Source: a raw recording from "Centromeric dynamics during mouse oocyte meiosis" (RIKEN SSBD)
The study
Confocal time-lapses of mouse oocytes in meiosis, on SUMO, PIAS ligases, Sgo2 and PP2A at centromeres, and on centromeric cohesion.

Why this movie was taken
It is one of several recordings of oocytes expressing tagged SUMO2 or SUMO3, in conjugatable (gg) or non-conjugatable (ga) form, or probably tagged UBC9, the SUMO-conjugating enzyme; the set presumably compares where they localise. By its folder name, this oocyte expresses SUMO2gg. Green is tagged SUMO2; magenta is not named for this set and is probably H2B-mCherry (chromosomes). No drug treatment is stated. It is one of two recordings in the session, probably consecutive parts. Each frame is a maximum projection of 10 planes 2.7 µm apart, so depth is lost and objects can overlap. 112 frames, about 6.62 min apart, 0 to 734.3 min from the start of this recording; the meiotic stage at the first frame is not recorded. 0.085 µm per pixel, 30 µm field. Smoothed, gamma 0.8, one fixed contrast per channel, so a weak channel may show mostly background. Bleaching is uncorrected. Two frames are missing (black). Whole-field jumps are probably microscope re-centring.

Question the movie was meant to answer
Where, if anywhere, is tagged conjugatable SUMO2 detected relative to the chromosomes, and does this change as the chromosomes move during meiosis?

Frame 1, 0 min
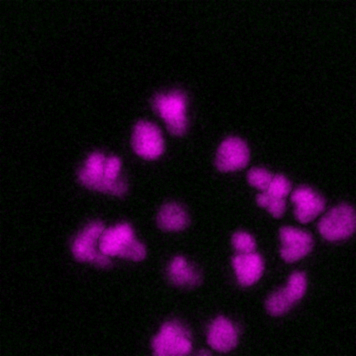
The subject is a mouse oocyte in meiosis, with its condensed chromosomes carrying a probable H2B-mCherry label. A mouse oocyte enters meiosis I with 20 bivalents, each a pair of homologues held together by crossovers and arm cohesin. After the nuclear envelope breaks down, microtubules normally assemble into a bipolar spindle that gathers and aligns them; separase then cuts arm cohesin so homologues part, while Sgo2 and PP2A protect cohesin at the centromeres. SUMO ligases such as PIAS proteins attach SUMO2 to target proteins, and the gg form keeps the C-terminal diglycine this linkage needs. The experiment asks whether tagged SUMO2 collects on chromosomes, at centromeres or elsewhere as they move.

The chromosomes are now fully compacted but not aligned: separate bodies, mostly about 2.5 to 4 µm across, lie scattered over more than 20 µm, and some are cut off by the field edge. This fits prometaphase I, but not its first minutes. An earlier recording that appears to follow the same oocyte loses its nucleus at least about 95 min before this point and ends in nearly the same arrangement. Several lobed bodies could be single bivalents or neighbours overlapping in projection, so a count of 20 is unsafe. Tagged SUMO2 is faint and mostly diffuse, with at most weak specks on a few bivalents, the clearest on an oval one. In that earlier recording it filled the nucleus, so release into the large cytoplasm at envelope breakdown has probably diluted it.

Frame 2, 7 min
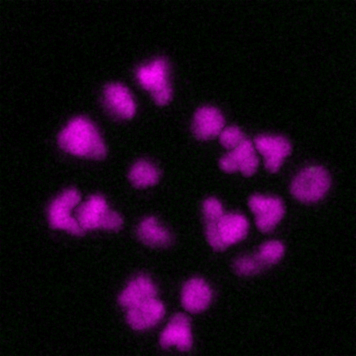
The bivalents have barely rearranged in these 7 min: once the shared shift of the whole set is removed, most keep their neighbours and move about 1 µm or less. That shift is probably re-centring or oocyte drift, so it is not evidence of spindle transport. Individual bivalents do turn or flex, as one two-lobed body now looks compact and others change outline, perhaps through early microtubule contacts or passive tumbling.

The scatter is now seen to be a loose ring about 25 µm across, with only a few bodies inside it. The ring is about as wide as a germinal vesicle, but it is probably not left over from the nuclear periphery. In the earlier recording of what looks like the same oocyte, the chromosomes drew into a knot about 19 by 14 µm after envelope breakdown, then spread outward into this ring over the next hour. In other mouse oocytes a growing ball of microtubules carries chromosomes to its surface at this stage, which would fit, although no microtubules are labelled here.

Tagged SUMO2 is still not broadly enriched. A weak speck stays on the same oval bivalent as before, and another appears on the rounded outlying one; these may be small residual SUMO2 sites, but they are too faint to place at centromeres.

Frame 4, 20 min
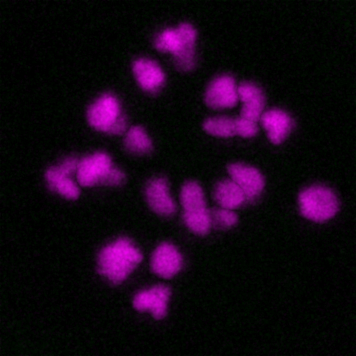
The bivalents are being turned as a group, by roughly 10°, mostly in the first half of the interval: those on opposite sides of the ring slide in opposite directions by about 2 µm. A rolling oocyte could do this without motors. Local moves differ: a central bivalent approaches the ring wall, several gather on the far side, and the rounded outlying one ends about 6 to 7 µm from its nearest neighbours, up from about 4.

These local moves suggest that early microtubules and motors are starting to push chromosomes individually, although cytoplasmic flow could add to them. The ring still spans about 25 µm, so there is no net gathering or alignment. Elongated and bent outlines probably reflect bivalents reorienting, with overlap in projection.

Tagged SUMO2 remains without clear enrichment: weak specks on a few bivalents, including the outlying one, come and go near the noise level.

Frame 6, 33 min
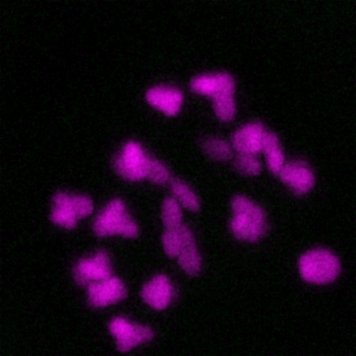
The bivalents are being carried round together while some also change arrangement inside the group. With the shared shift removed, those on opposite sides of the ring move up to 2 to 3 µm in opposite directions, and the flanks follow the same sense, a turn of roughly 10° that is faster in the second half. This favours rotation over shear, and a rolling oocyte could account for much of that motion without motors.

Rotation does not explain the interior. The central bivalents first crowd together, then form a chain of slender bodies reaching toward one wall, probably as microtubules pull or reorient them, though tilt and overlap in projection could contribute. One bulky body now shows two lobes, more likely a turning bivalent or separating neighbours than homologues parting.

The group's span has scarcely shrunk and the outlying bivalent stays isolated, so there is still no congression. Tagged SUMO2 remains unenriched on chromosomes.

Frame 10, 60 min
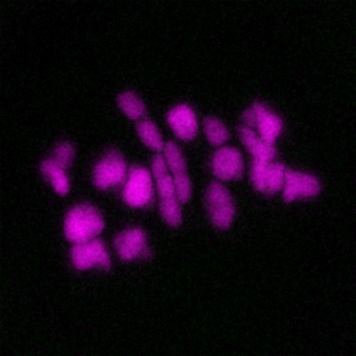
The bivalents now start to gather, but along one direction only. Those on opposite sides of the ring close in steadily, so the group's shorter dimension falls from about 24 to 15 µm by 53 min and then levels off, while the longer stays near 24 µm. The isolated bivalent moves in too, ending about 3 µm from its neighbour, centre to centre. Rotation within the image plane cannot produce this, so motors on a forming spindle are probably moving chromosomes, although a ring tilting toward edge-on could contribute.

In the interior, the tangled slender bodies sort into two nearly parallel rods 5 to 6 µm long, lying across the group's long dimension. In other mouse oocytes, prometaphase bivalents collect in a belt around the spindle before forming a tight plate. A side view of such a belt, with some bivalents lying along the spindle axis, would fit, but without labelled microtubules or kinetochores this is a guess.

Tagged SUMO2 still shows no chromosomal enrichment, so at this contrast early gathering brings no detectable recruitment.

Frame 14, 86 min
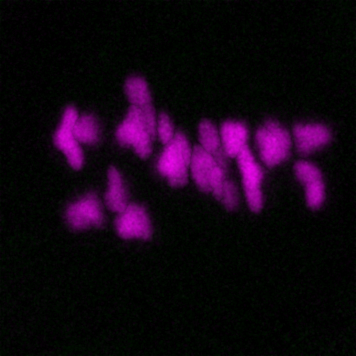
The bivalents are now sorting into order rather than gathering further. The group still spans about 24 by 14 µm, but on one half its width falls from about 11 to 8 µm as a crowded cluster opens into a band of distinguishable bodies. More bivalents are drawn out into rods, most lying roughly parallel across the band's long dimension. Attachments pulling homologous centromeres toward opposite poles would probably produce this, and it strengthens the belt-like prometaphase idea, though the spindle axis remains inferred.

The other half lags. A bulky body there resolves by 73 min into a slender rod and a second body, so it was probably overlapping bivalents. The second body appears to move about 5 µm past its neighbours, mostly between 66 and 79 min, to join a bent rod. The gap left behind separates whole bivalents and is not anaphase; a tilted, open belt or delayed congression could explain it.

Tagged SUMO2 is still not visibly enriched on these elongating chromosomes.

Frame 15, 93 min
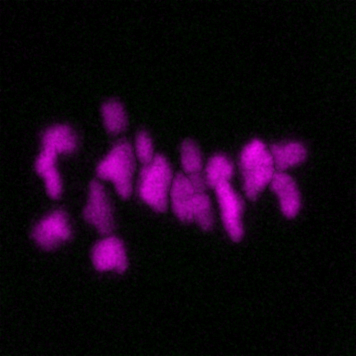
The bivalents are making small local adjustments without gathering further: once the shared shift is removed, most move about 1 µm or less, and the group still spans roughly 23 by 15 µm. On the lagging half, the slender bivalent moves about 0.5 µm toward the band and nearly touches its cluster, while its former partner shifts slightly the other way, so their centres go from about 3 to 4 µm apart. The gap beyond the bent rod also narrows by about 1 µm. Such opposing short moves probably reflect motors and unstable kinetochore attachments tugging bivalents separately, though a tilting belt in projection could mimic them.

On the ordered half, the two end bodies close up against each other and their neighbour. One outer body parts visibly from the cluster beneath it; this could be a whole bivalent or a stretched homologue, but a single local gap is not anaphase.

Tagged SUMO2 remains without detectable enrichment.

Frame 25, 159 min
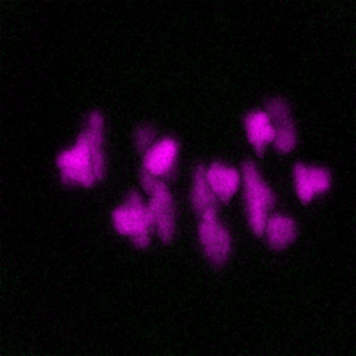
The bivalents briefly tighten into one band, then loosen again, so congression is under way but not stable. By 106 min the lagging bodies have risen to join the rest and the earlier gap has closed, which supports delayed congression. At about 126 min nearly all bivalents lie in a belt under 10 µm wide, yet by 159 min the group is again about 23 by 14 µm, broken into clusters with gaps between them.

Individual excursions drive much of this. The outer body, dim and nearly 6 µm long at 126 min, stands clear of the belt and seems to rejoin it by 139 min, so it was probably a whole bivalent rather than a stretched homologue. Others on the opposite half then jut out. In other mouse oocytes, many bivalents go through one or more rounds of attachment correction before biorienting stably [PMC3898714]; that could explain this, although belt tilt may add to the widening. No homologues visibly segregate, and tagged SUMO2 remains unenriched.

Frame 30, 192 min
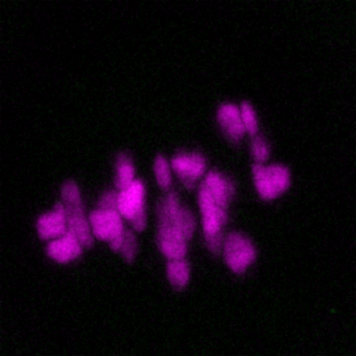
The bivalents are still exchanging places along the inferred spindle axis, and the two halves of the belt now behave oppositely. Relative to the central column, the end cluster on one flank slides about 4 to 5 µm parallel to the rods, mostly by 185 min, and comes level with it. The central rods barely change direction, so rotation of the whole group cannot explain this. The bright oval body beside it juts out at 172 min, then drops back among its neighbours. On the opposite flank, the outlying chain ends 1 to 2 µm farther out, and the group widens from about 14 to 16 µm.

A small body breaks away from the central column at 185 min and touches it again by 192 min. This was a transient excursion, not anaphase, of either a small bivalent or one end of a stretched one. Such reversals probably reflect unstable attachments still being corrected.

Tagged SUMO2 remains unenriched; an isolated speck far from the chromosomes is probably noise.

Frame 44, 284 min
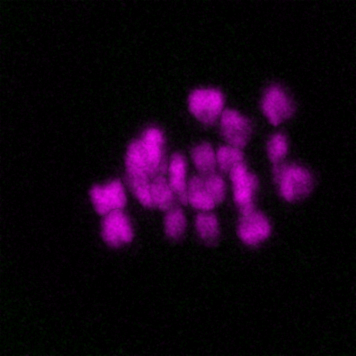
The bivalents still do not hold a stable plate, although one side of the belt becomes tidier. The small body that broke away at 185 min keeps protruding for more than an hour, alternately touching the column and standing clear of it, notably at 205, 218 and 245 min; only by 271 min does it lie level with its neighbours along a fairly straight edge. The opposite edge does not settle: one bivalent stands alone until about 232 min, then rejoins the outer chain, while the oval body moves outward by 238 min and remains outlying. Unstable attachments are probably still being corrected bivalent by bivalent.

The isolated bivalent looks four-lobed at 205 to 225 min, as expected of homologues still joined by a crossover.

Most rods tilt together by 251 min, then return upright by 284 min as many look shorter and rounder. This suggests the whole spindle or oocyte rocks and tilts, though reduced stretching could contribute. The small bodies separating in projection are not evidence of anaphase. Tagged SUMO2 remains unenriched, and the isolated speck has gone.

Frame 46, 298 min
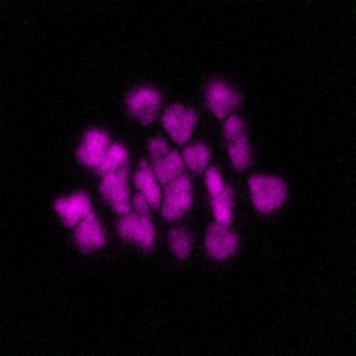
The bivalents still oscillate about the belt without forming a stable plate, on top of a rocking of the whole group. With the shared shift removed, the set turns by roughly 7 to 9° by 291 min and the rods tilt together, then it turns about half-way back. This is best explained by spindle or oocyte rotation, probably with some tilt in depth.

Individual bivalents also move. A small body at the tidier edge appears to move inward by about 2.5 µm, then outward again, within about 13 min, so that edge is not yet settled. On the outer flank, two small lobes become a rod nearly 5 µm long, clear of the bulky neighbour that overlapped them; they are probably one stretched bivalent. Such reversals fit kinetochore attachments still being corrected, though rocking in projection could mimic some of them.

Gaps open between whole bodies, without coordinated parting of homologues, so this is not anaphase. Tagged SUMO2 remains unenriched.

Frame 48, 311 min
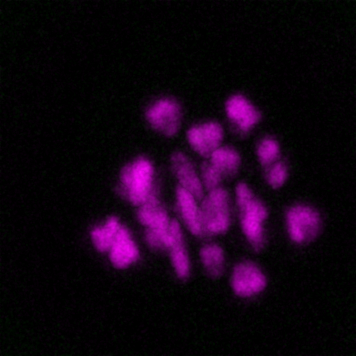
The bivalents are stretching along the inferred spindle axis while those at the belt's edges move outward, so they still form no stable plate. With the shared shift removed, two bodies on one edge move about 1 µm outward. On the opposite edge, a rounded body that touched a central rod pulls away, their centres going from about 4 to 5 µm apart, mostly after 304 min. The group widens from about 16 to 17.5 µm along the rods but not across them, so in-plane rotation alone cannot explain this.

In the crowded interior, compact bodies resolve into slender, nearly parallel rods 4 to 5 µm long, probably as opposing kinetochore pulls stretch bivalents, though tilt or shifting overlap could contribute. The outer-flank rod now shows two lobes joined at a waist, which supports one bivalent whose homologues remain linked. Without coordinated parting, this is not anaphase. Tagged SUMO2 remains unenriched, even on stretched chromosomes.

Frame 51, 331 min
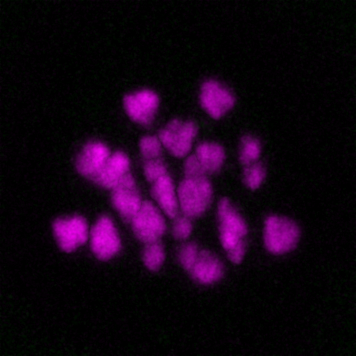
The bivalents are still shifting individually rather than settling into a plate, and the stretching of the last interval is not sustained. Some interior rods give way to rounder bodies with small ones beside them, while two staggered rods line up end to end by 324 min and then look like a beaded chain. Changing kinetochore pulls probably explain this, though tilt and overlap in projection could contribute.

On one flank, a two-lobed mass opens into two separate bodies, their centres going from about 2 to 3 µm apart, mostly by 318 min. They part across the rods rather than along them, and each is about as large as neighbouring bivalents, so they are probably two whole bivalents, not segregating homologues. At one edge, a rounded body closes on its small neighbour after 318 min.

The outer-flank bivalent becomes a continuous rod at 318 min, then regains its waist, supporting linked homologues. Tagged SUMO2 remains unenriched.

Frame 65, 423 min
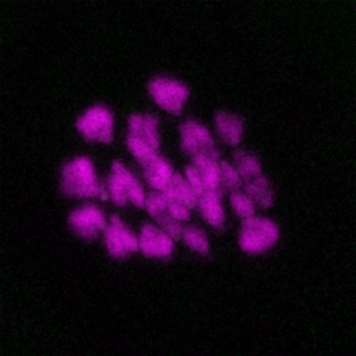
The bivalents tighten into a more compact belt but still do not form a stable plate. The group goes from about 21 by 17.5 µm to about 18.5 by 16 µm, briefly nearer 14 µm along the rods at 390 min. Bodies jutting from one edge draw back, mostly by 344 min, and that edge stays fairly level, so congression is probably succeeding there. Opposite, two outlying bivalents slide together by about 4 µm relative to that edge, approach the belt by 390 min, then stand clear again; attachment correction or belt rotation could explain this.

The interior bivalents lengthen into tilted, parallel rods by 364 to 377 min, then many look shorter or crowded by 423 min. The outer-flank bivalent becomes a slender rod over 5 µm long, then two close lobes again. This fits kinetochore pulls rising and relaxing with homologues still linked, though tilt could contribute.

No coordinated parting indicates anaphase. Tagged SUMO2 shows no strong enrichment, but its signal starts to rise across the spindle region, and by about 417 to 423 min a few faint specks stand out on the chromosomes. They are too weak to assign to centromeres.

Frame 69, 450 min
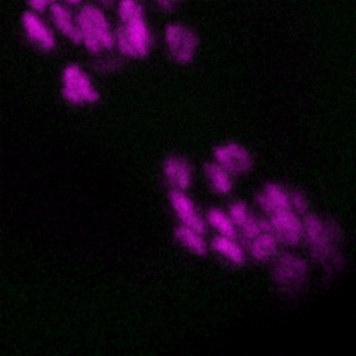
The oocyte enters anaphase I: homologues part and travel to opposite spindle poles. Up to 437 min the bivalents still form one group, with the interior ones drawn into tilted parallel rods. By 443 min they have resolved into more numerous, smaller bodies in two unequally spread sets, with a few still between them. By 450 min at least 7 to 8 µm of clear space separates the sets, both partly lost from view. The chromosomes separate roughly along the rods, which supports the inferred spindle axis; that axis also swings, probably with the spindle or oocyte.

Such abrupt, coordinated parting fits separase cutting arm cohesin. Several segregating bodies look two-lobed, as expected of sister chromatids held by protected centromeric cohesin.

Anaphase begins without a tight plate, so my earlier emphasis on ongoing attachment correction may have been too strong; enough bivalents were probably attached to satisfy the checkpoint, whose response to a few misaligned chromosomes is weak in mouse oocytes [PMC3898714].

Tagged SUMO2 shows faint specks on some chromosomes from 430 to 443 min, barely above noise, and none on the visible parts of either set at 450 min. A weak diffuse signal fills the spindle region, including the space between the sets, so segregation starts without strong SUMO2 recruitment.

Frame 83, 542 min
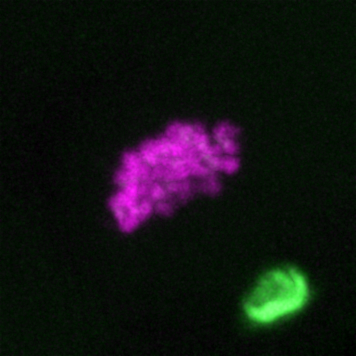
The retained chromosome set completes segregation and packs together, and as it does so tagged SUMO2 is recruited to it strongly. At 463 min the chromosomes form a loose rosette, probably seen nearly end-on. By 483 min they are a dense mass, then a crescent about 10 µm long, fitting telophase I clustering. SUMO2 rises above its surroundings on this chromatin from about 457 to 463 min, coats most of the mass by 490 min and stays high until about 523 min. The chromosome label cannot be leaking into the SUMO2 signal, because equally bright bivalents showed almost none earlier. A wave of SUMO conjugation on chromatin after anaphase would explain it.

Between 529 and 542 min the mass loosens to nearly 13 µm, perhaps as the set enters prometaphase II, and the SUMO2 coat fades into bright foci. Their number and compact form suggest pericentromeric regions, although centromeres are unlabelled.

Tagged SUMO2 also marks a separate body about 6 by 4.5 µm, first glimpsed at the field edge by 476 to 483 min and then brightening severalfold, strongest along its far rim. It lies on the crescent's concave side and is elongated roughly parallel to it, so it is probably the midbody region between the sets; in other cells SUMO2/3 marks both the chromosomes and the spindle midzone after anaphase [PMC6721559]. The other set is out of view, so I cannot tell which stays in the oocyte.

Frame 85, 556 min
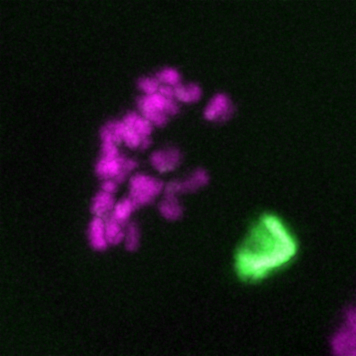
The retained chromosomes disperse from their telophase cluster, which strengthens the case for prometaphase II, and SUMO2 leaves most of each chromosome while staying in foci. The dense crescent resolves into distinct bodies by 549 min, then opens into an arc about 17 µm across by 556 min, with several chromosomes off its concave side. Tilt alone would not open so many gaps, so an assembling meiosis II spindle is probably pushing them apart.

The SUMO2 foci are now resolved on many individual chromosomes, often one or two per body and at one side or end rather than along the arms. One forked body keeps its shape as it comes clear, as expected of a dyad whose sister arms have parted while centromeric cohesin holds, and a SUMO2 focus lies near its fork at both times. Mouse centromeres sit at the chromosome ends, so the joined end of a dyad is where they should be. SUMO2 is therefore probably pericentromeric here, where cohesin must be kept until meiosis II, although no centromere marker confirms it. The foci are already dimmer than at 542 min.

The SUMO2 body sharpens into an angular cap, its bright rim facing away from this set. A second chromosome mass, brought into view largely by a shared shift, lies beyond it. It is probably the sister set; SUMO2 sitting between the two supports a midbody remnant.

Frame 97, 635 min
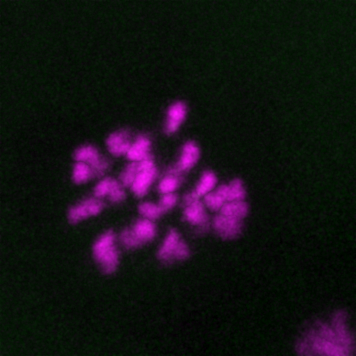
The retained chromosomes reassemble into an open rosette, as expected while a meiosis II spindle organises them. They first spread into an arc over 20 µm long, then gather by 582 min, leaving one body about 4 µm outside; it comes within about 2 µm by 595 min and has joined by 609 min. From 609 min the set is a cluster about 15 µm across, many two-lobed bodies pointing outward at its rim. They are probably dyads in prometaphase II, perhaps seen nearly along the spindle, with no tight plate yet.

The SUMO2 foci dim as this happens. At 562 to 569 min they still mark many dyads; on one V-shaped dyad the focus sits at the apex, where the two sister centromeres should be joined, which strengthens the pericentromeric reading. By 582 to 595 min they are weak, and from 615 min only a few faint ones remain. The recruitment is thus a pulse lasting about two hours after anaphase, probably ended by SUMO removal or by loss of the modified proteins.

The SUMO2 body becomes a V whose apex abuts the sister set, then a broad stack of curved bands, possibly one domed sheet sampled in widely spaced planes. Mouse oocyte midbodies form a cap bulging toward the polar body [PMC10654508], so the sister set is probably polar-body chromatin. The body leaves view still bright, so its disassembly is not shown.

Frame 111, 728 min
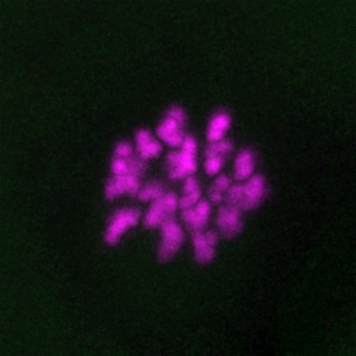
The retained chromosomes settle into a compact, evenly filled rosette, probably as the meiosis II spindle draws dyads toward its equator. The set narrows slowly from about 15 to nearly 14 µm, less than earlier rearrangements but with no lasting outliers. The dyads stand in loose, roughly parallel rows with gaps between them until 681 min; by 695 min they have largely filled the gaps. One rim dyad still moves out and back, ending 2 to 3 µm from its neighbour.

Many rim dyads keep two lobes and point outward, as expected when centromeres face inward and arms trail, with sisters still joined. A metaphase II plate seen nearly face-on would look like this, so my "no tight plate yet" was too firm: depth is lost, and late prometaphase II remains possible. Sisters do not part, so there is no anaphase II; whether this is the usual metaphase II arrest cannot be told.

Tagged SUMO2 keeps only a few faint foci on some dyads, far weaker than after anaphase I. Its diffuse signal now outlines an oval zone holding the chromosomes, brighter than a dark shell around it, probably the spindle region and the organelles that surround it. The probable polar-body set leaves view, and the SUMO2 body does not reappear, so its fate is unknown.

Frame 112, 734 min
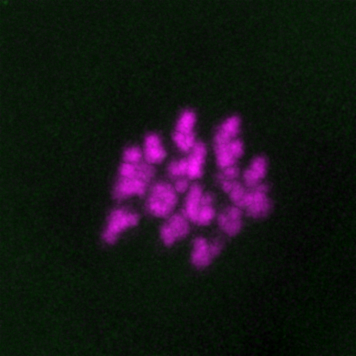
The dyads keep shifting within the presumed meiosis II spindle, and sister chromatids do not part. With the shared shift removed, the set turns by about 5°, with opposite sides moving up to 0.5 µm in opposite senses, so spindle or oocyte rotation probably explains much of the motion.

Rotation does not explain the local changes. Two interior dyads merge into one rounded body, while one rim dyad moves inward by nearly 1 µm and its neighbour stands farther from the interior, their centres going from about 3 to nearly 4 µm apart. Kinetochore pulls could do this, though tilt and overlap in projection could contribute. Gaps reopen, so my "settle" was too strong: the set is still about 14 µm across but not static, and late prometaphase II and metaphase II both remain possible.

Tagged SUMO2 ends the recording with at most a few faint foci on the dyads. Its strong chromosomal signal was confined to telophase I and early prometaphase II, alongside the probable midbody body, so recruitment follows the meiosis I to II transition rather than chromosome alignment itself.

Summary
This mouse oocyte goes from prometaphase I into meiosis II. Spindle motors and kinetochore pulls probably drive the chromosome movements, while regulated loss of cohesin sets what can part; spindle, kinetochores and cohesin are unlabelled. Compact bivalents begin in a ring about 25 µm across (0 min), at least about 95 min after envelope breakdown judging by an earlier recording of apparently the same oocyte; the ring partly rotates from 7 to 33 min. From 33 to 60 min they gather into a belt-like group, and by 86 min many are drawn out into parallel rods. Until 437 min individual bivalents leave and rejoin this belt, probably during attachment correction, with some apparent motion from tilt and overlap. Homologues part between 437 and 450 min, as expected once arm cohesin is cut. One set packs together by 483 min and is coated with tagged SUMO2, then disperses by 556 min into apparent dyads carrying SUMO2 foci, whose sisters presumably stay joined by protected centromeric cohesin. The foci fade by about 595 min. The dyads form a rosette about 14 µm across and keep shifting, without anaphase II, to 734 min: late prometaphase II or metaphase II.

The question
The movie answers it: tagged SUMO2 is recruited to chromosomes mainly after anaphase I. During gathering and alignment there are at most faint specks on some bivalents (0 to 13 min, and again from about 417 min). From 457 to 463 min SUMO2 rises on the retained set, covers it by 490 min and stays high to about 523 min. From 529 min it resolves into foci, one or two on many dyads and at the apex of a V-shaped one at 562 min, so probably pericentromeric; these fade by 582 to 595 min, leaving a few faint foci to the end. A second accumulation is off the chromosomes: a body seen from 476 to 483 min, beside the retained set and between the two sets by 556 min, probably the midbody region. Another SUMO2gg oocyte of this session repeats the chromatin coat, foci and body, while a non-conjugatable SUMO3 oocyte shows none of them, which supports conjugation. SUMO2ga itself, and a centromere marker, are still needed.

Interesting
1. SUMO2 arrives on chromatin as homologues finish segregating and then narrows to foci as meiosis II begins. It may modify pericentromeric proteins just when centromeric cohesin must survive without an intervening interphase. I am confident of the pulse, fairly confident of the pericentromeric position, and not of the function. Co-image a kinetochore marker and Rec8 or Sgo2, and inhibit the SUMO E1 enzyme after anaphase onset, scoring early loss of sister cohesion.

2. The SUMO2 body becomes a cap, V and curved bands between 542 and 595 min, its convex side toward the probable polar body, like the cap described on mouse oocyte midbodies [PMC10654508]. SUMO2 conjugates may build or remodel it. Confidence is high for the accumulation and moderate for its identity. Co-image tubulin and MKLP1, with SUMO2ga as control.

3. Anaphase I begins without a sustained tight plate, after more than 300 min of bivalent excursions, whereas other oocytes of this session gathered into a compact band first. The checkpoint may tolerate unaligned but attached bivalents, or tagged protein, imaging or viewing angle may matter. Confidence is moderate. Track kinetochores and microtubules in three dimensions, with Mad2 and uninjected controls. Diffuse SUMO2-channel signal also falls until about 300 min and then rises, mostly after anaphase; raw intensities would show whether this is new synthesis or changed depth.

